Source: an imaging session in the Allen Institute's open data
# VIP cells that gratings suppress are excited by coherently moving dots

VIP interneurons in mouse visual cortex are known for two things: they become active when the animal runs, and strong visual patterns tend to shut them down. The mouse in this session hardly ran, which left their visual side unusually exposed. Gratings suppressed them, as expected. But a wide field of bright moving dots excited all 56 VIP cells studied in three visual areas, though from a low starting level. The cells responded most when the dots moved together, and most of those with a preferred direction favoured the way the world slides past an animal walking forward.

A fourth area, RL, held a group of VIP cells that broke the pattern. They became active when the wide field failed to appear, and they dipped when the mouse twitched, just as VIP cells elsewhere rose. In this mouse, one genetically defined cell class carried different and sometimes opposite signals in neighbouring areas.

## The circuit and the experiment

VIP cells are inhibitory neurons named for the vasoactive intestinal peptide they make. Other work has shown that they mainly inhibit somatostatin (SST) interneurons, which inhibit both the excitatory pyramidal cells and the VIP cells themselves. When VIP cells win this contest, pyramidal cells are released from inhibition. Whatever drives VIP cells therefore helps decide when cortex amplifies its input. Only VIP cells were recorded here, so every statement about their partners is an inference.

The animal was a head-fixed, six-month-old male, free to move on a wheel, with no task and no reward. Its VIP cells carried the calcium indicator GCaMP6f. For 69 minutes, four areas were imaged together at two depths each, between 107 and 235 µm below the surface. They were primary visual cortex (V1) and the lateromedial (LM), posteromedial (PM) and rostrolateral (RL) areas. The account rests on 73 clearly active cell bodies: 19 in V1, 19 in LM, 18 in PM and 17 in RL. Dim cells are left out.

The mouse first saw small gratings that mapped receptive fields, then 80 large high-contrast gratings, and then two minutes each of blank grey and black. The main experiment was 2,024 one-second showings of bright dots on a dark screen, half a second apart. Each trial held a wide field of dots, a small central patch, or both moving in different directions. Coherence, the share of dots travelling the same way, was 100%, 60% or occasionally zero.

The mouse moved for only 3% of the session, typically at about 3 cm/s. Activity is given as a percentage of each cell's baseline fluorescence. A "response" is the mean change from just before a stimulus to its last 0.7 seconds.

## 1. Gratings suppress the cells and dots excite them

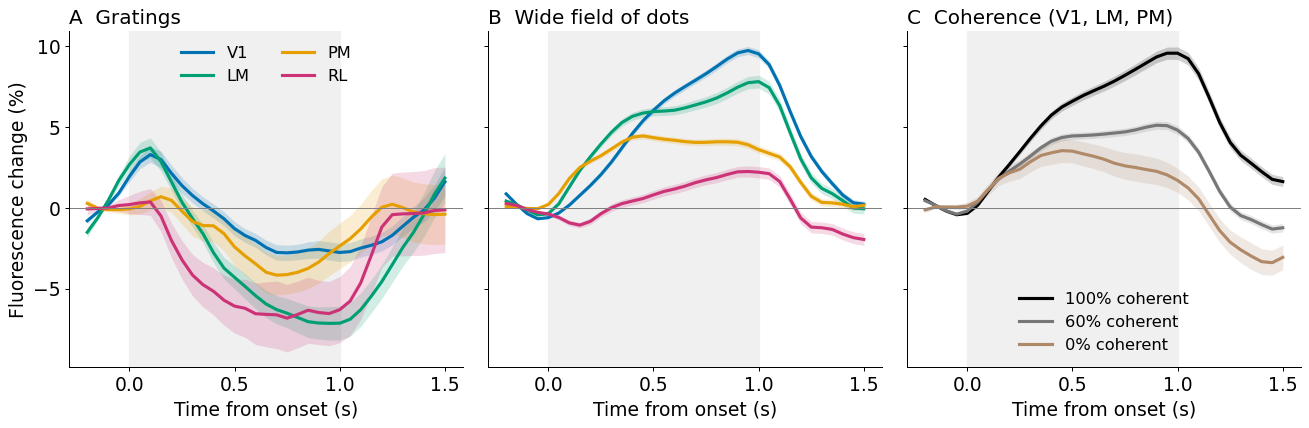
*Mean activity around a one-second stimulus (grey). Bands show standard errors across trials.*

Gratings reliably suppressed 34 of the 73 cells and excited one. In V1 and LM, activity began to recover in each grey gap and was cut down by the next grating, which explains the early bump in panel A. With the mouse still, V1 and LM cells sat about 1% above baseline during the grating block, against 21% and 26% on the blank grey screen that followed.

The wide dot field excited 63 cells, including every one in V1, LM and PM. Mean responses were 7.2% in V1, 6.4% in LM and 4.0% in PM. RL was divided, with seven cells excited and six suppressed. The responses lasted through 50 minutes of repetition, and all 56 cells outside RL still responded on trials with no wheel movement. Stray screen light was far too small to explain them, and the cell bodies brightened two to four times as much as the tissue around them.

Dots excited the cells relative to the dark gaps between trials, but V1 and LM cells averaged only about 6% above baseline over the dot block. That is below their level on blank grey, and also on black (10% and 27%). Even a fully coherent field lifted them only to 13–14%. Each showing may therefore excite cells that the whole sequence holds down, although the blocks came in a fixed order.

Suppression by strong gratings is well established, as is excitation by faint ones (Millman and colleagues, eLife, 2020). One guess is that the dots, although bright, act like a faint grating, supplying excitation without recruiting enough SST inhibition to overturn it. The two stimuli also differed in background brightness, so the deciding feature is not isolated here.

## 2. The cells signal that dots have appeared before signalling how they move

Coherent motion was the stronger drive. Across V1, LM and PM, the response to the wide field alone was 2.7% for incoherent dots, 5.6% at 60% coherence and 9.0% at full coherence. Including trials with a patch, as panel C does, lowers the last two to 4.5% and 7.5%. Of all 73 cells, 43 responded reliably more at 100% than at 60%, and three responded less. The screen gave off the same amount of light in these conditions, so the cells were sensitive to the organisation of the motion.

That sensitivity took time to develop (panel C). At 0.15 seconds, activity had risen by just under 2% whatever the coherence, mainly in LM and PM and partly from stray light. The traces separated at about 0.25 seconds, when direction also first became readable from the population. By one second, coherent dots had raised activity by 9.6%, while the response to incoherent dots had sagged to 1.7%.

Individual cells had their own pace. Most reached half of peak between about 0.1 and 0.6 seconds, in a similar order in the two halves of the dot block (rank correlation 0.83). Fifteen of 37 LM and PM cells did so within 0.2 seconds, against two of 19 in V1, where most cells ramped throughout the stimulus. These times describe calcium build-up and do not show which area spikes first.

Outside RL, coherence helped even when the dots went the wrong way. Raising it from 60% to 100% lifted the response to a cell's best direction from 6.7% to 11.6%, and to the opposite direction from 3.2% to 5.5%. A detector that subtracts opposing motions would have shown a fall in the second case. A plausible mechanism is a quick input reporting onset, followed by pooled excitation from many motion-sensitive neurons with differing preferences. Sensitivity to coherent motion is known to be widespread across mouse visual areas (Sit and Goard, Nature Communications, 2020).

## 3. Three areas favour front-to-back motion, and PM is split

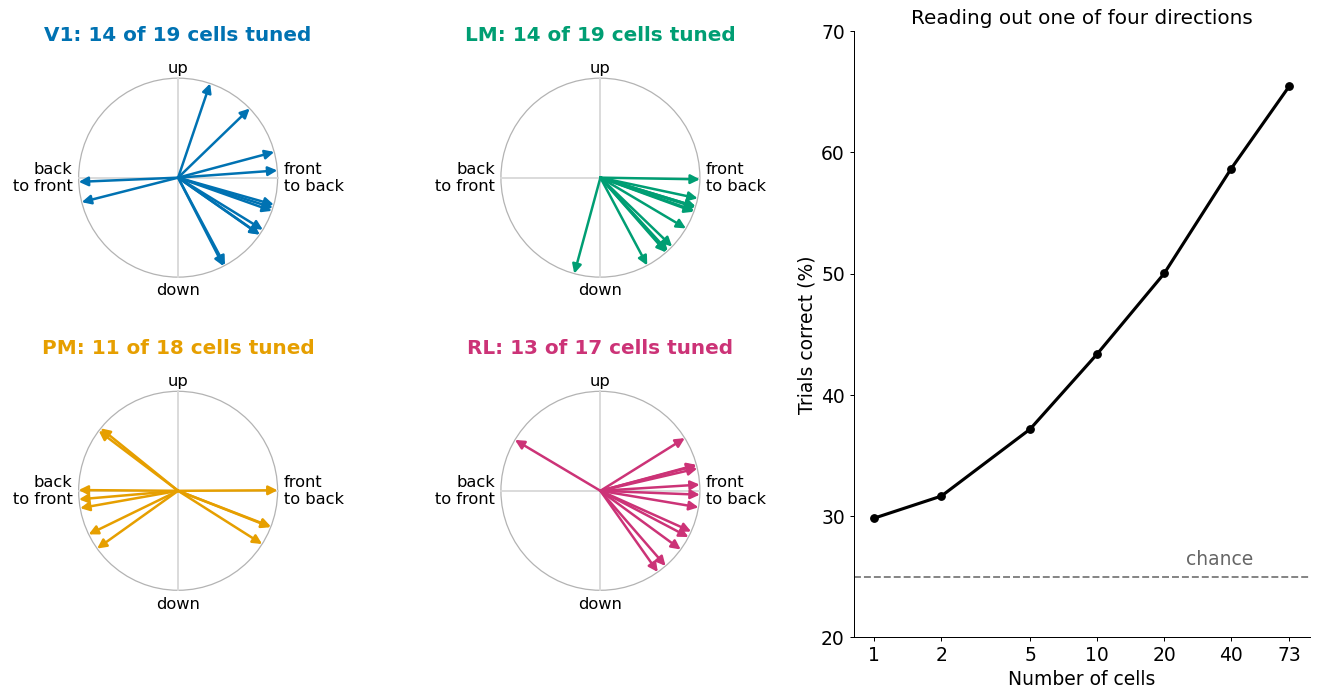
*Each arrow is one tuned cell's preferred direction for the wide field, assuming the standard screen orientation. At right, how accurately randomly chosen cells identify the direction of a fully coherent field on held-out trials.*

Fifty-two of the 73 cells had a reliable direction preference, and it shifted by a median of only 17° between the two halves of the dot block. In V1, LM and RL, 37 of the 41 tuned cells leaned front-to-back. LM was the most uniform. All 14 of its tuned cells leaned downward, with a mean preference 34° below horizontal. At full coherence, LM responded with 11.2% to front-to-back motion, about as much to downward motion, and 4.4% to back-to-front.

PM did not share the bias. Seven of its 11 tuned cells preferred back-to-front motion, compared with four of 41 elsewhere. The eye drifted very slightly with the dots, but allowing for eye movement, pupil and wheel changed the cells' preferences by a median of only 3°.

Single cells were poor witnesses. One cell identified which of four directions had been shown on 30% of trials, where chance is 25%. Ten cells reached 43%, twenty reached 50% and all 73 reached 65%, with no sign of a ceiling. On their own, PM (51%) and V1 (50%) did better than RL (44%) or LM (40%).

Millman and colleagues found a front-to-back bias in V1 VIP cells using faint gratings, with only weak responses in stationary mice. Here the bias appears with bright dots, in a resting animal, and in two higher areas. It therefore does not need a running signal and probably comes from biased visual input. One guess is that these cells prepare cortex for the flow produced by walking forward. Each area was sampled at one site, however, so the PM difference could reflect the part of the visual field sampled.

## 4. A patch moving against the background weakens the response

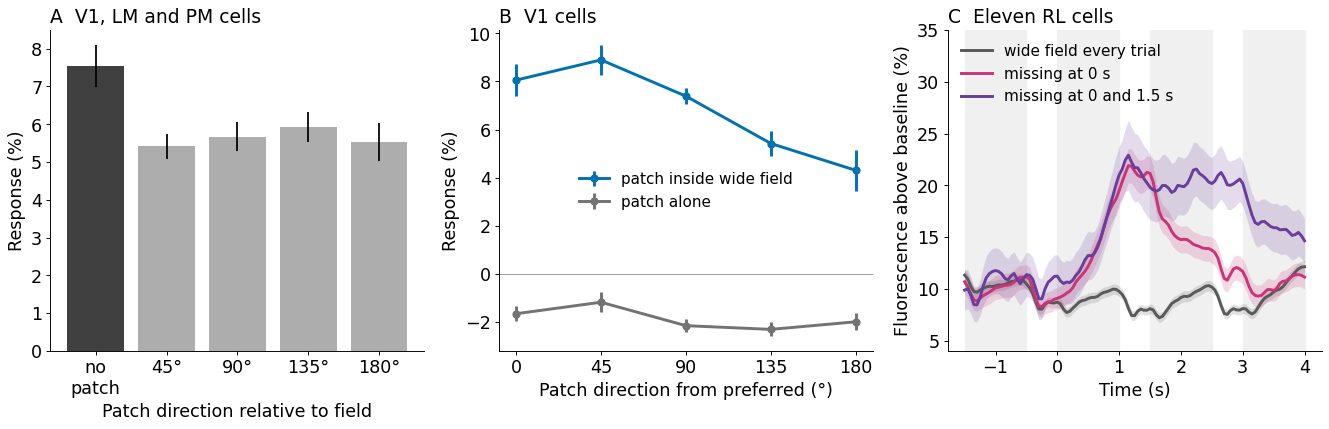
*A: responses to the wide field with and without a differently moving patch, pooling 60% and 100% coherence. B: V1 tuning to the patch, with each cell's preference taken from separate trials. C: RL cells when only the patch is shown; grey bars mark trials.*

If VIP cells served to highlight objects, a patch moving against its background might excite them. This one did the opposite. It lowered the response in V1, LM and PM from 7.5% to 5.6%, a loss of a quarter. The loss was about the same whether the patch differed from the field by 45° or 180°. Nine cells showed the reduction reliably on their own, and none showed an increase.

V1 cells nevertheless registered what the patch was doing. Eleven of 19 were sensitive to its direction when it lay inside the wide field, against two of the 54 cells in other areas. Position may contribute, since five of the seven mapped V1 receptive fields lay 10–20° from the centre of the screen, though several elsewhere lay as close. The tuning was largely a shared suppression. An upward-moving patch halved the V1 response, from 8.9% to 4.5%, and no direction raised the average above its level without a patch.

This tuning depended on the surroundings. Inside the wide field, a V1 cell's preferred patch direction gave 8.1% and the opposite gave 4.3%. With the patch alone, the difference shrank to 0.3 percentage points, and average V1 activity simply kept falling from the previous trial.

The simplest mechanism is a threshold. The wide field may bring a VIP cell into its firing range, where local motion can cut its output, whereas a silent cell has nothing to lose. The overall loss may arise because the patch replaces part of a uniform flow, or because its border recruits inhibition. No patch moved with the field, so these two cannot be separated. A patch better centred on the receptive fields might also give a different answer.

## 5. A group of RL cells rises when the wide field is missing

On one trial in five, only the patch appeared and the rest of the screen stayed dark. Most VIP cells fell quiet. Eleven of the 17 RL cells instead became more active than on wide-field trials, something only one of the other 56 cells did.

Their activity climbed slowly, from 9% above baseline to 22% after 1.2 seconds (panel C above). If the wide field was missing again on the next trial, they held a plateau near 20%, with no second surge. When it returned, they lost about half of their gain within half a second. The rise did not depend on the patch's direction or coherence. It was as large when the mouse was still, and it did not track how much the pupil widened.

VIP cells are known to ramp up when a familiar image is left out of a regular sequence (Garrett and colleagues, eLife, 2020). The RL cells resemble them, but nothing here requires an expectation. A slow rise, a plateau and a prompt fall are what release from inhibition would produce, and these cells sat at 14–19% on blank screens. Each wide field may hold them down, with the half-second gap too short for recovery. But there were no fully blank trials, and small central gratings excited several of these cells, so a slow response to the patch itself remains possible.

RL also stood somewhat apart at rest. With stimulus responses set aside, pairs of cells within an area fluctuated together with correlations near 0.3. Pairs spanning V1, LM and PM had correlations of 0.19–0.23, while pairs linking RL to another area had only about 0.12.

## 6. A twitch pushes PM cells up and superficial RL cells down

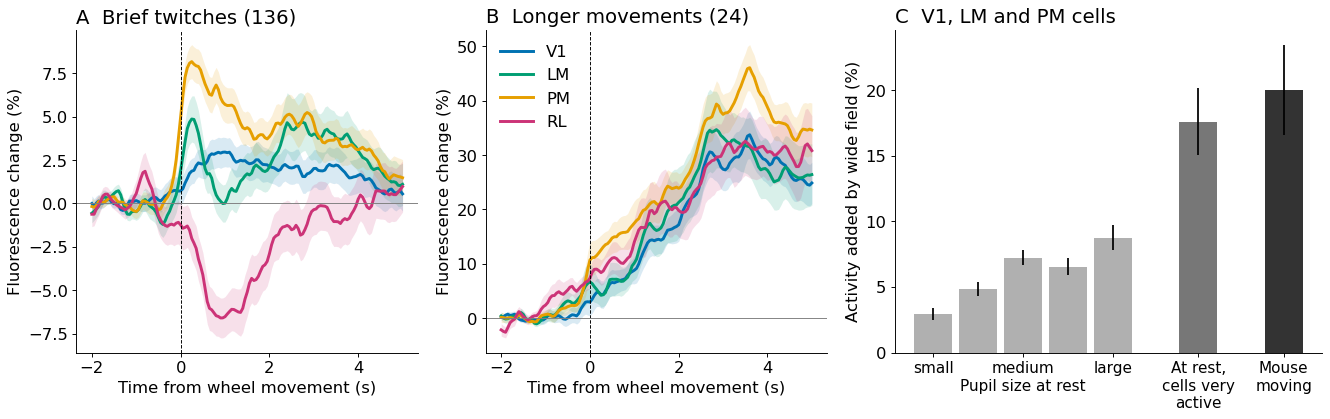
*A and B: activity around the start of wheel movements, with average stimulus responses removed. Note the different scales. C: the response on wide-field trials minus that on patch-only trials, in different states.*

On 136 occasions the resting mouse briefly jogged the wheel, typically by about 2 mm. These tiny movements split the areas. PM cells rose by 8.2% within a quarter of a second, more than their mean response to the dots, and 11 of 18 did so reliably. LM cells gave a brief 5% pulse and V1 cells a sustained rise of about 3%. RL cells fell by 6.6%, reaching their low at 0.9 seconds, with nine of 17 reliably suppressed. The pupil followed more slowly, peaking at about 1.5 seconds.

The cells gave little warning. Only about 0.2 seconds before the wheel turned did PM begin to rise. That lead is two imaging frames, and an unrecorded shift of posture could have come first.

The dip came from the nine cells in the upper RL plane, which fell by 11%, while the eight deeper cells were mixed. Tissue movement therefore cannot be wholly excluded. But the dip far outlasted the twitch, and nearly silent structures in the same images dimmed by 1% or less. The RL cells that rose most when the wide field was missing tended to be those that twitches suppressed most (rank correlation about −0.6), partly because both traits were stronger in the upper plane.

PM cells probably receive a fast motor or neuromodulatory input. The RL group may receive inhibition triggered by the same event. RL is known to combine vision with whisker input, so touch is one candidate source, though this is a guess.

## 7. Sustained movement unites the areas, and active cells respond more

When movement continued, the disagreement vanished. Across 24 longer movements, all four areas rose together, peaking about three seconds after the start. Sixty-eight of the 73 cells were reliably more active during movement and none was reliably less active. Area averages rose by 27–47%, and even the RL group rose by 39%. One cell distinguished movement from stillness with 75% accuracy and five cells with 87%, where chance is 50%.

Movement also tripled the response to dots. In V1, LM and PM it grew from about 5.5% to 16.7% on the 72 wide-field trials with movement, most of them within one eight-minute stretch. The patch alone produced no rise during movement, so the increase was tied to the stimulus.

Quiet arousal worked in the same direction. As the resting pupil widened, the response to the wide field stayed near 5%, but activity between trials climbed, and it fell away when the field was missing. Measured against those patch-only trials, the wide field added 3 percentage points with the smallest fifth of pupil sizes and 9 with the largest (panel C). On 63 resting trials when the cells were already over 20% above baseline, it added 18 points, close to the 20 it added during movement.

The effect of the dots thus grew with the cells' ongoing activity, whether or not the wheel turned. A cell already near threshold should turn the same input into more spikes. The indicator's steeper response at high activity, and the extra light admitted by a wide pupil, could also contribute. Other work shows that cholinergic axons in cortex stay active throughout locomotion (Reimer and colleagues, Nature Communications, 2016), which makes acetylcholine a candidate for the slow shared rise.

## What this suggests about the circuit

In this one mouse, the animal's own movement was the strongest drive to VIP cells, and coherent visual motion added to it. If they release pyramidal cells from inhibition as they do in other experiments, cortex would be amplified under the conditions of walking through the world. That final step is a hypothesis, since the dots here never depended on the mouse's movement.

The resting state revealed differences that sustained movement covered up. V1 cells combined local motion with its surroundings, LM cells agreed on one direction of flow, PM cells reacted promptly to the smallest movements, and a group of RL cells filled the pauses in wide-field stimulation. Whether these roles belong to the areas, or to VIP subtypes that happened to lie in each imaged field, will take other animals to settle.

